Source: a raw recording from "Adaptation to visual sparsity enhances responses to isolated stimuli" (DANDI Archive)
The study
The authors image genetically targeted neurons of the motion-vision pathways in the optic lobe of living, head-fixed Drosophila while the fly views light and dark patterns. They ask how these neurons adapt to stimulus sparsity, that is, whether contrast changes are rare and isolated or dense.

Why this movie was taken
It is one recording of many across cell types, not chosen for what it shows, and may be uneventful. Tm3 neurons (medulla cells of the ON, or brightening, pathway) express GCaMP6f (UAS-GC6f/+; Tm3/+), brighter when calcium is higher. Female, 2-7 days old; one two-photon plane, 930 nm excitation. Top: fluorescence. Bottom: difference from each pixel's median in this clip (grey none, white brighter, black dimmer). The clip is one minute, starting 10.9 min into a 15 min recording; 4 raw frames are averaged per frame, about 0.31 s apart at the stated 13 frames/s (the file also carries a conflicting rate of 3). Background was subtracted, images smoothed, contrast fixed. Stimulus identity and times, spatial scale and orientation are not recorded. Speckle is photon noise; paired black and white edges may be tissue motion; faint stripes may be stray stimulus light. No motion or bleaching correction was added for this clip.

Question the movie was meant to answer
Does calcium in Tm3 neurons change during visual stimulation, and if so when, where and in which direction?

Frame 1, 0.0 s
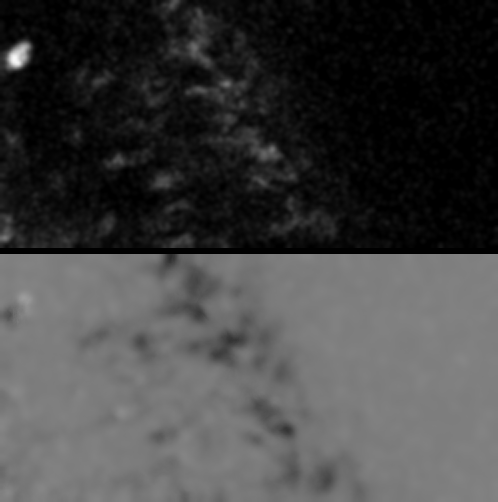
Tm3 neurons carry brightness increments through the fly's motion pathway. From other work, photoreceptors drive lamina cells such as L1, whose glutamate inhibits its ON targets. Brightening reduces that release, so Tm3 depolarizes, calcium enters, and its cholinergic terminals excite T4 direction-selective cells in the deep medulla and further targets in the lobula. The sign change is not made at the L1 synapse alone, because GABAergic inhibition also shapes ON responses [PMC6845231]. Each Tm3 samples a small patch of visual space, so neighbouring columns should respond according to where and when light changes. The experiment asks how far these calcium signals depend on whether contrast changes are rare or dense.

Here GCaMP6f outlines patchy Tm3 arbors: an oblique band of closely spaced, probably columnar processes, with sparser patches on one side and almost no labelled tissue on the other. The band may be one medulla layer, but the frame cannot say which. Many of its patches are darker than their own median, so calcium there is in a relative trough, probably between responses or during darkening; the sparser patches deviate less. The dimming is patchy and mostly unpaired, which favours lower calcium over tissue movement, though one frame cannot settle this. The isolated, very bright body, possibly a soma or thick neurite, has paired light and dark edges, so its change looks like slight displacement.

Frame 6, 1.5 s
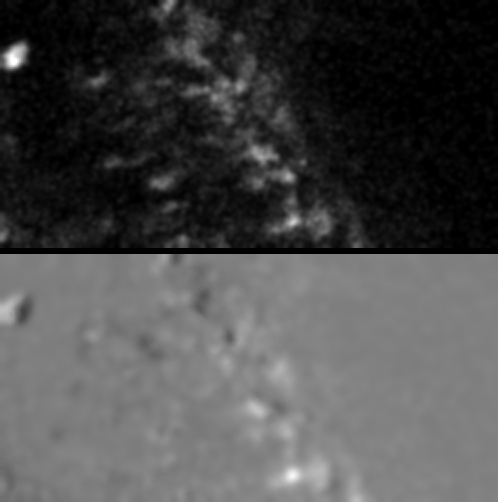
The Tm3 arbors go from a calcium trough to a fast, shared rise, as expected if their columns had just received a brightness increment. GCaMP6f dims further along the band until about 0.6 s and stays low through 1.2 s, so the earlier trough was still deepening at first. By 1.5 s most patches have recovered to or above their medians within about one averaged frame, probably as L1's glutamatergic inhibition lifts and depolarization opens calcium channels.

The lower end of the band leads: it is already recovering at 1.2 s and now overshoots most, while the upper end is only near its median. Because neighbouring columns view neighbouring points, a bright edge sweeping across them could produce this order, but so could unequal responses to one flash. The sparser patches outside the band change less.

The bright body's paired edges show a small tissue shift, which may explain some light-dark pairs in the band but not its widespread brightening.

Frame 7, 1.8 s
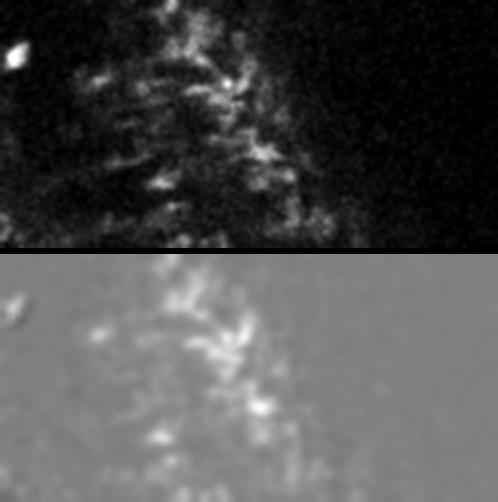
The Tm3 calcium rise has now spread into the middle and upper band, while the end that led is already falling. Middle and upper patches go from near their medians to well above them within one averaged frame, whereas the lower end loses about half of its overshoot. This staggered rise and fall favours a bright edge or pattern crossing neighbouring columns over unequal responses to one flash, although different response delays remain possible. The quick decline suits Tm3's transient ON response, known from other work: depolarization fades, calcium is pumped out or buffered, and GCaMP6f releases it within a few hundred milliseconds.

The sparser patches outside the band, nearly unresponsive before, now brighten too; they may be processes of Tm3 cells in another layer. The bright body's weaker dark edge shows the tissue shifting again, which could exaggerate individual spots, but the upper band's broad, unpaired brightening is probably calcium.

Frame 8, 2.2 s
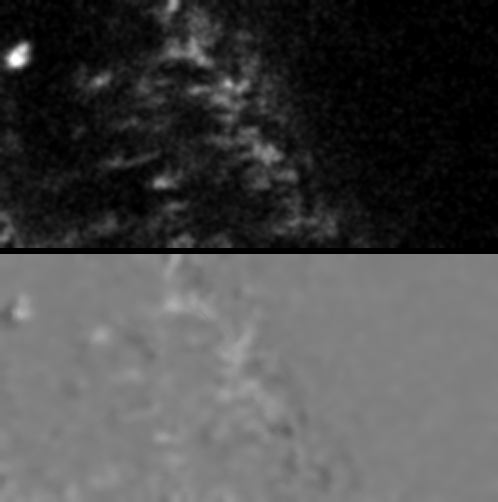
Calcium now falls along the whole Tm3 band, ending the response almost as quickly as it began. The middle and upper arbors lose most of their overshoot within one averaged frame and stay only slightly above their medians, while the lower end, which rose first, has slipped to or just below its own. Decay thus roughly follows the order of onset, as expected if each column gives a brief response as a bright feature passes, though different response delays could still do this.

Calcium entry has probably dropped sharply, letting extrusion and GCaMP6f unbinding dominate. Either the ON response is adapting under steady light, or darkening has restored L1's glutamatergic inhibition; without stimulus times these cannot be separated.

The sparser patches fade too, consistent with shared drive. The bright body's paired edges have reversed, showing another small shift, but it stays bright, so focus loss is an unlikely cause of the widespread dimming.

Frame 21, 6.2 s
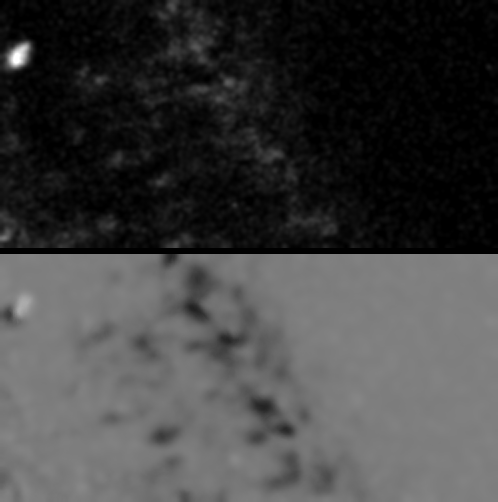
The Tm3 arbors give two more brief calcium responses, the second again led by the lower columns, and end in the deepest trough of this interval. The first response had undershot by 2.8 s, mainly in the upper band. A short rise at 3.1 s returned most of the band to about its median, with lower-middle patches clearly above theirs, and was gone by 3.4 s. After a further sag and partial recovery, calcium rose just past the median in the lower and middle columns at 5.2 s while the upper band was still slightly below. By 5.5 s the upper band was above its median and the lower end had already dropped. By 6.2 s nearly the whole band and many sparser patches are well below their medians, while the bright body is displaced but undimmed, so focus loss is unlikely.

The lower end therefore rises and falls about one averaged frame ahead of the upper band, as it did at 1.5-1.8 s. A repeated order fits a pattern that crosses the columns in the same direction again, but also a fixed difference in delay between these processes; the weaker lower response shows only that drive varies. The shared fall probably reflects darkening: renewed L1 glutamate would hyperpolarize Tm3 and cut calcium entry. An undershoot after the ON response remains possible. Because medians include active periods, troughs may simply be Tm3's resting level.

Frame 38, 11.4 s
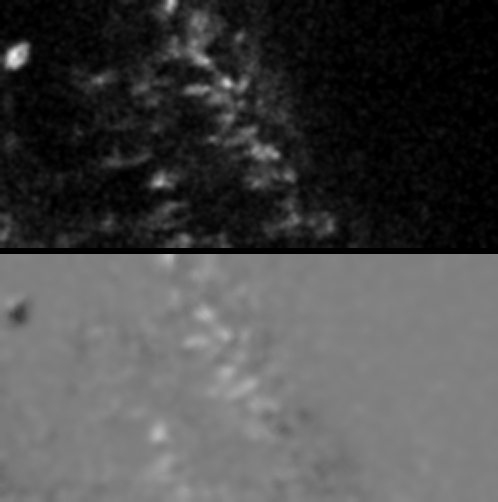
Tm3 calcium drains to a steady floor, stays there for about three seconds, then returns from the lower columns upward. The 6.2 s state was only partway down: fluorescence keeps falling with a time constant near half a second, as expected if calcium entry has stopped and only clearance and GCaMP6f unbinding remain. By about 7.4 s the band and sparser patches are nearly gone, at roughly a fifth of their medians, and they stay so through 10.2 s. Such a flat, prolonged low with no rebound favours a rest level during a pause in brightening over a brief post-response undershoot. Sustained darkness holding Tm3 hyperpolarized would look the same. The clip's medians therefore lie well above rest, probably because closely spaced responses normally sum.

By 10.8 s the lower columns are nearly back at their medians while the upper band and its neighbouring sparser patches remain well below. At 11.4 s the upper and middle band are slightly above, and the lower end has slipped just below again. Renewed brightening, with L1 inhibition lifting and calcium entering, has thus probably reached the lower columns slightly earlier, in the same order as the first response. The bright body also dims during the pause, by roughly a quarter, but later than the arbors. Whether this is its own calcium or a small focus change, it is too small to explain the arbors' loss of about four fifths.

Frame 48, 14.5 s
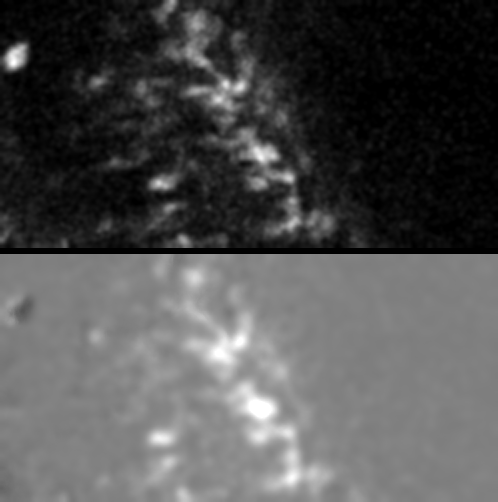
Tm3 calcium completes two closely spaced, moderate rises, lapses, then surges across the whole band. At 11.7 s the lower end is slightly above its median while the upper band dips; by 12.0 s the upper, middle and lower-middle arbors peak and the lower end has already fallen, so the lower columns again run about one averaged frame ahead. All of this is gone by 12.3 s. Calcium then stays mostly below the medians until 14.2 s, lowest in the upper band, apart from a brief rise in one lower-middle patch at 13.5 s, probably brightening confined to a few columns. This trough is shallower than the earlier floor, so the arbors probably never reach rest before the next drive.

The lowest arbors start the next response at 14.2 s, and by 14.5 s the whole band and most sparser patches join in a much larger rise, so the lower end's earlier weak responses reflect weak drive rather than inability to respond. This probably reports a stronger or wider brightening. The first responses after the long pause were the smaller ones, so rest-dependent recovery from adaptation alone cannot explain the size. The bright body shifts slightly and brightens little, which argues against a global intensity artefact.

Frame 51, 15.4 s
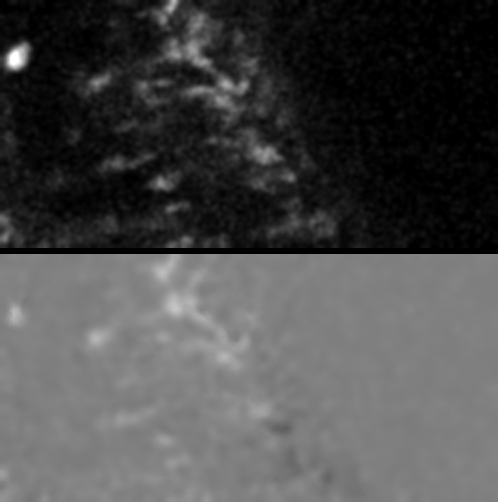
The Tm3 surge drains from the lower columns first, while the upper band holds its calcium longer. Between 14.5 and 14.8 s the lower end loses most of its overshoot and the middle and lower-middle band about half, whereas the upper arbors barely change. At 14.8 s the lower end is only modestly above its median, and by 15.4 s it is slightly below. The strongest lower-middle patch stays elevated through 15.1 s, and upper arbors remain modestly above their medians at 15.4 s. The fast losses suit calcium entry that stops abruptly, leaving extrusion, buffering and GCaMP6f unbinding to finish the decline.

A single indicator decay rate would not by itself produce this difference, so the upper columns probably received later or longer brightening, although unequal peaks and baselines also contribute. In the lower and middle band the peak did not outlast one averaged frame, supporting a transient ON response, but adaptation to steady light and renewed L1 inhibition on darkening remain inseparable. The upper patches' small final gain accompanies a shift of the bright body, so it is not clear evidence of new calcium entry.

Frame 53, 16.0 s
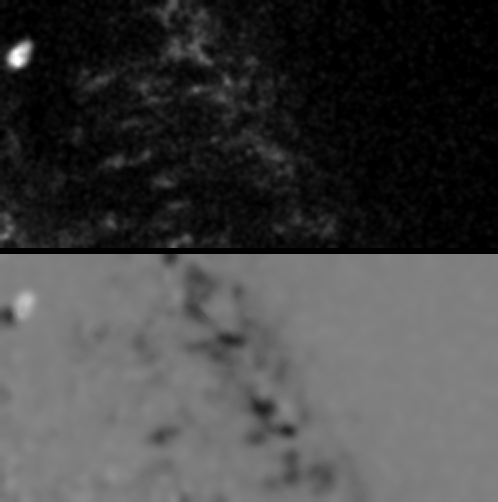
Calcium in the Tm3 arbors falls again, taking the upper and middle band from modestly above their medians to well below them in about 0.6 s. The lower end, already partly low at 15.4 s, deepens by 15.7 s, when the upper band still has mixed light and dark edges. By 16.0 s dimming is broad and mostly unpaired along the whole band, while most sparser patches settle near or slightly below their medians.

This renewed drop revises the 15.4 s picture of passive clearance after an abrupt stop: weak calcium entry probably persisted in upper columns until about then. Its loss fits darkening that restores L1 inhibition, although adaptation could also end it. Because faint arbors remain visible, calcium has probably not reached the earlier prolonged floor. The bright body is displaced but undimmed, so motion explains much of the 15.7 s pairing but not the general fall.

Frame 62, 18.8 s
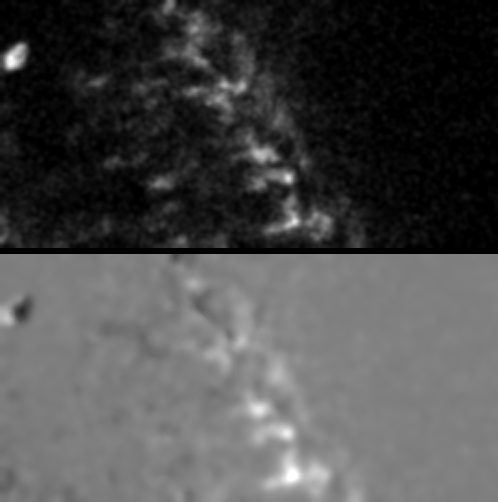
Tm3 calcium finishes draining to a low floor, pauses there, then returns in two steps, each begun by the lower columns. The fall continues past 16.0 s with a time constant of about half a second, as in the earlier drain; by 16.9-17.8 s the arbors and sparser patches almost vanish, while the bright body persists. This plateau again fits a pause in brightening or sustained darkness holding Tm3 near rest.

At 18.2 s the lower columns have regained much of their signal while the upper band is still near its floor. By 18.5 s the upper and middle band catch up to their medians, but the lower columns, which did not climb further, remain below theirs. By 18.8 s the lower columns surge to the strongest signal, the upper and sparser arbors still near their medians. This is the same order as at 1.5, 5.2, 10.8 and 14.2 s. Such regularity favours either brightening that repeatedly crosses the columns in one direction or a fixed delay between them, rather than an order that changes with each response. Calcium entry as L1 inhibition lifts would explain the speed. Tissue shift accounts for the upper band's paired edges, but not the broad lower rise.

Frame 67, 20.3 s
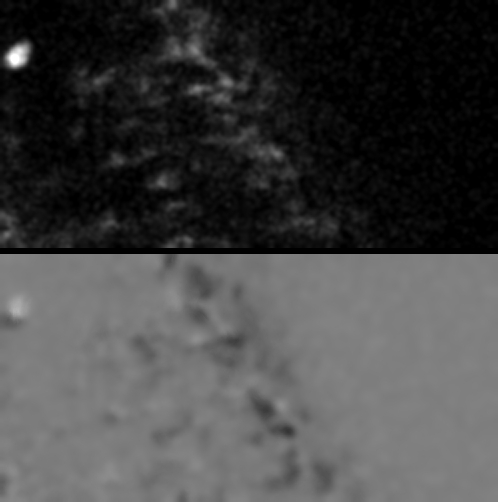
Tm3 calcium spreads from the lower columns to the whole band, sustains a brief two-peaked response, then drops below the median. At 19.1 s the upper and middle arbors and the sparser patches join the surge while the lower end is already weaker, so lower columns again lead, as at 1.5 s. The upper arbors and sparser patches sag sharply by 19.4 s, with the lower end holding better, and most rebound at 19.7 s. Such a quick rebound implies renewed calcium entry, probably from a second brightening about 0.6 s after the first, although a dip of one averaged frame could be partly motion.

By 20.0 s the lower columns are at or below their medians while upper arbors remain slightly above; by 20.3 s dimming spans the band. Lost drive, through darkening or adaptation, fits this fall. The bright body brightens as the arbors dim, arguing against a general intensity loss. Visible arbors show that calcium has not reached its floor.

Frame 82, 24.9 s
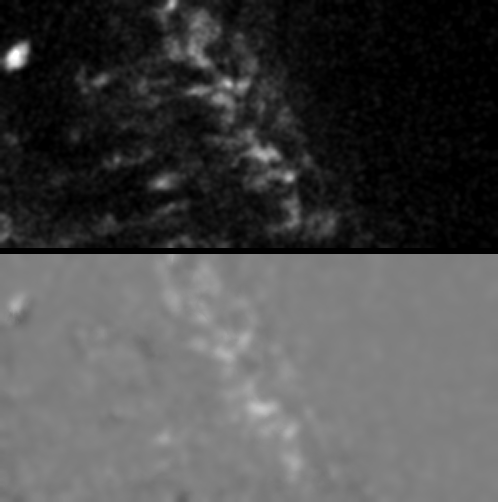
Tm3 calcium rebounds briefly, drains to its floor for a third time, then returns from the lower columns upward. The 20.3 s fall was interrupted first in the lower columns, which were recovering at 20.6 s while the upper band was still far below its median. By 21.2 s the band was modestly above its medians, probably from a weak brightening. By 21.8 s the arbors are below their medians again, and from about 22.8 s they and the sparser patches almost vanish. The same patches reach a similar depth each time, which supports a resting level with little calcium entry, during a pause in brightening or sustained darkness.

The lower end starts to recover at 24.0 s. By 24.3 s the lower and lower-middle arbors are clearly above their medians while the upper band is still well below, and only at 24.9 s do the upper and middle arbors rise above theirs; most sparser patches have merely recovered. Brightening that lifts L1 inhibition has probably reached the lower columns earlier, as in the previous responses, and here the delay is about two averaged frames. The bright body persists through the trough, so focus loss does not explain it. The response is still moderate after the pause, though it may not have peaked.

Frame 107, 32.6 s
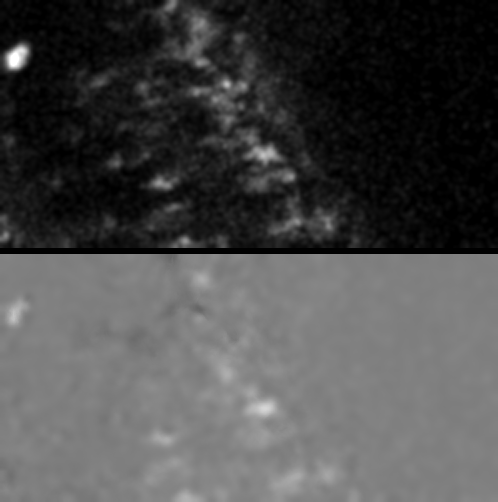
Tm3 calcium is driven almost continuously, with repeated band-wide responses that never let the arbors return to their floor. After a modest rise, the lower columns dip by 26.2 s while upper ones stay near or slightly above their medians. The whole band and many sparser patches surge at 26.5 s and again around 27.1 s, fall to about their medians at 27.7 s, and rise once more: the lower and middle columns at 28.0 s, the upper ones at 28.3-28.6 s, by when the lower end has faded. Such quick renewal implies fresh calcium entry before clearance is finished, probably as successive brightenings lift L1 inhibition. Weaker responses follow, including one at 31.4 s strongest in the lower-middle columns. At 32.3 s the upper band is clearly below its median while the lowest arbors are slightly above, and by 32.6 s the middle and lower band has recovered.

The lower-first order continues, so low upper columns beside high lower ones are partly a moment in one travelling or delayed response. The lower sparser patch dips and rises with the lower-middle band, whereas the upper sparser patch joins mainly when the upper band does. This supports the earlier guess that they are Tm3 processes in another layer, sharing columns with the band. The local pattern is hard to explain by focus change. Even the deepest trough leaves the upper arbors at about half their median, far above the earlier floor.

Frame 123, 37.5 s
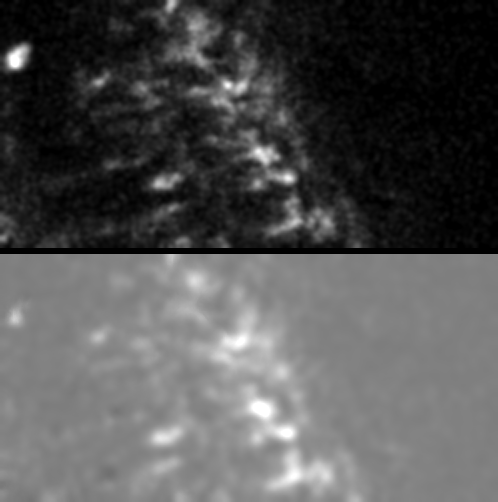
Tm3 calcium keeps cycling, with the lower columns rising first each time, and then surges in all columns together. Lower columns are above and upper ones below their medians at 34.2 s, and the upper band rises at 34.5 s as the lower end fades. The sequence repeats more strongly: at 35.1 s the upper arbors and upper sparser patches are clearly low beside raised lower arbors, and by 35.4 s nearly the whole band and the lower sparser patch brighten. The apparent seesaw is thus largely one response reaching the lower columns about one averaged frame before the upper ones. Opposite changes in one plane are hard to explain by bleaching or focus. A moderate rise in the upper and middle band fades at 36.6 s, when the bright body's shifts may account for the fine paired edges.

Lower and lower-middle columns rise again at 36.9 s, and by 37.5 s the whole band and most sparser patches brighten strongly, probably as wide brightening lifts L1 inhibition. Thin processes now visible crosswise to the band, among the sparser patches, modestly support these being Tm3 neurites in other layers. The lower end goes from its trough to a strong peak within 0.9 s, so its preceding low was not lost responsiveness.

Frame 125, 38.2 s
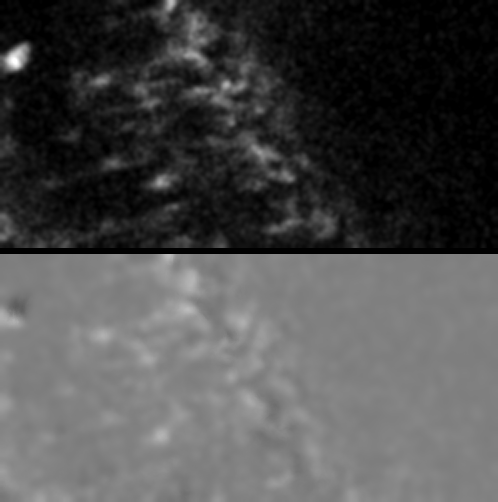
Calcium drains from the Tm3 arbors within about 0.6 s of the shared surge, but not everywhere at the same rate. By 37.8 s the lower and middle band has lost much of its overshoot, the lowest arbors most clearly, while the upper band and the sparser patches largely hold theirs. By 38.2 s the lower columns are close to their medians and the upper arbors and several sparser patches only modestly above. Drive has probably stopped or adapted, leaving extrusion and GCaMP6f unbinding to finish, with upper columns receiving later or longer brightening, as at 15.4 s.

The lower sparser patch outlasts the nearby lower band at 37.8 s. If both belong to the same columns, as guessed earlier, their layers may differ in calcium entry or clearance; otherwise they may sample different points in space. A thin crosswise process is clearer at 37.8 s, again suggesting neurites linking layers. The bright body's paired edges show tissue shift at 38.2 s, so fine light-dark pairs in the band are not reliable calcium differences.

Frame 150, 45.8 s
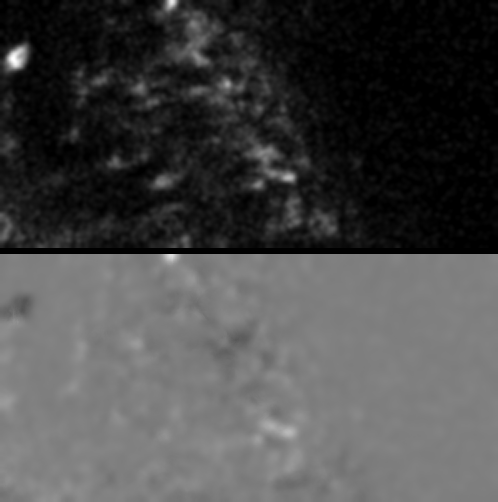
Tm3 calcium gives several more brief responses, most of them starting in the lower columns, before the drive weakens after about 42 s. The lowest arbors are strong at 38.5 s while the upper band is near its median, and by 38.8 s the response spans the band and the lower sparser patch. A weaker sequence follows at 40.0-40.3 s, so that by 40.6 s the lower-middle arbors are already below their medians while the upper ones remain modestly above. At 40.9 s the lower columns rise again, and at 41.2 s the whole band and the sparser patches brighten together before falling within a second. The alternation of lower and upper columns is therefore mainly a delay of about 0.3 s within each response, as expected from brightening that crosses the columns or reaches some of them later. Smaller rises follow until lower columns at 44.9 s and most of the band at 45.2 s respond moderately. At 45.8 s only a small group of lower-middle processes is still clearly raised, without a matching dark edge, while middle arbors lag.

The arbors never approach the near-vanishing floor here, so pauses in calcium entry were short. The lower sparser patch mostly follows the lower-middle band, but at 43.4 s it brightens with only slight changes in its neighbours, so separate drive or layer-specific calcium entry cannot be excluded.

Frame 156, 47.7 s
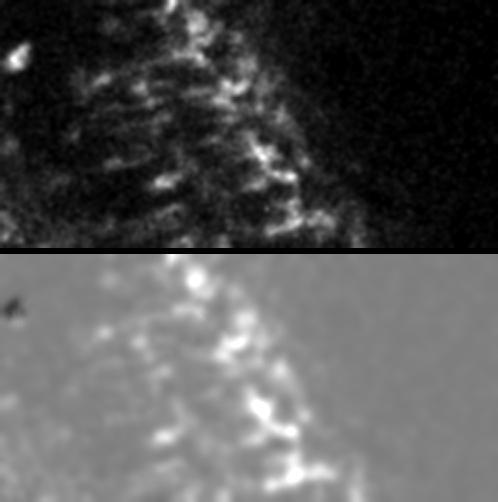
Calcium in the Tm3 band first sags, then recruits in two steps: the lower columns alone, followed about 1.2 s later by every column. At 46.2 s the upper and middle arbors dip below their medians and the lower-middle spot fades, so its 45.8 s response was brief. By 46.5 s the lowest arbors surge while the upper ones rise only modestly. The lower end then stays high through 47.4 s, far longer than the single-frame peak at 14.5 s. Tm3 calcium is therefore not always transient; calcium entry probably continued there through repeated or longer brightening.

By 47.7 s the upper and middle arbors jump to strong signal within one averaged frame, probably as wide brightening lifts L1 inhibition. The lower sparser patch brightens strongly only now, not with the lowest band. Thin crosswise neurites slant between layers, so this patch may share columns with band arbors farther up rather than with its nearest neighbours.

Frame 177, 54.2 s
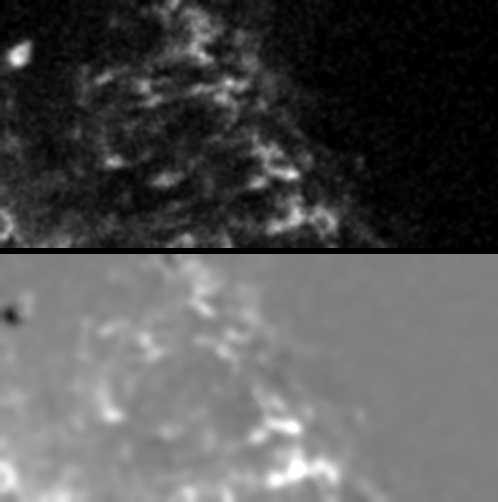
Tm3 calcium stays high, and its rapid flicker gives way to slow change, most strikingly in the lower columns. The whole band remains strong to 49.5 s, when the upper and middle arbors are at least as bright as at 47.7 s after a partial sag. From about 50 s the lower columns' changes from one averaged frame to the next are about a fifth of what they were before. The lowest arbors stay at or above their 37.5 s peak level through 54.2 s, while the upper band sags around 51 s, recovers by about 53 s and then fades. Continued calcium entry probably holds the lower columns up: steady or very dense brightening could do this, since responses spaced more closely than the roughly half-second clearance would fuse. A lasting plateau is unlike the transient Tm3 responses to ON flashes in other work [PMC6845231], so changed drive rather than one long flash is my guess.

The same lowest processes are lit as in the earlier surges, and they had been almost dark at the calcium floor, so slight displacement does not readily explain their brightness. The lower sparser patch fades after 49.5 s despite the bright lower band, while a neighbouring one strengthens to about 53 s. Among these sparser patches ring-like and curved profiles also become clearer as the bright body shifts, so their changes may partly be drift into a slightly different plane.

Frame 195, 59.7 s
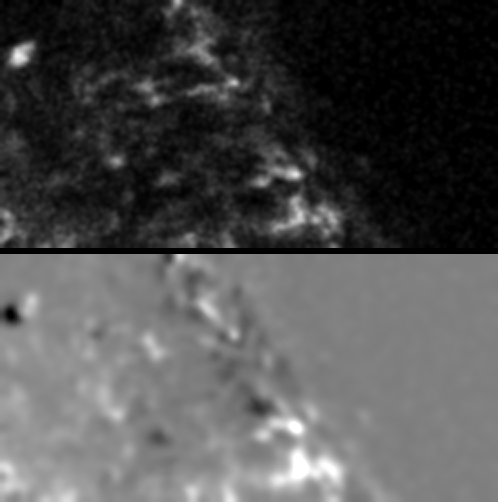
Calcium ebbs in the upper and middle Tm3 arbors while the lowest arbors hold their plateau. The middle band declines smoothly to about its median by 55.7 s and slightly below afterwards. The upper band falls below its median by 55.4-55.7 s, rebounds briefly at 56.3 s, and sinks below again by 57.2 s. The middle band's decline over seconds is much slower than the half-second clearance after earlier drive stopped, so calcium entry there is probably tapering rather than ceasing. Both regions still shine several times brighter than at their earlier floor. The lower-middle arbors and the sparser patch nearest the lower band weaken too.

The lowest arbors remain as bright as in their strongest earlier surges to 59.7 s, in the same arrangement and with almost no flicker. Persistent paired edges in the upper band and the displaced bright body show that the tissue has slid by a small amount, and the changed picture among the upper, lower-middle and sparser arbors means that part of their ebb may be displacement. The lowest arbors are simply carried along with their pattern intact, so their lasting brightness is more likely sustained calcium than processes moved into the plane. Continued local drive is the simplest cause, but without stimulus times it remains a guess, as does slower calcium clearance in those columns.

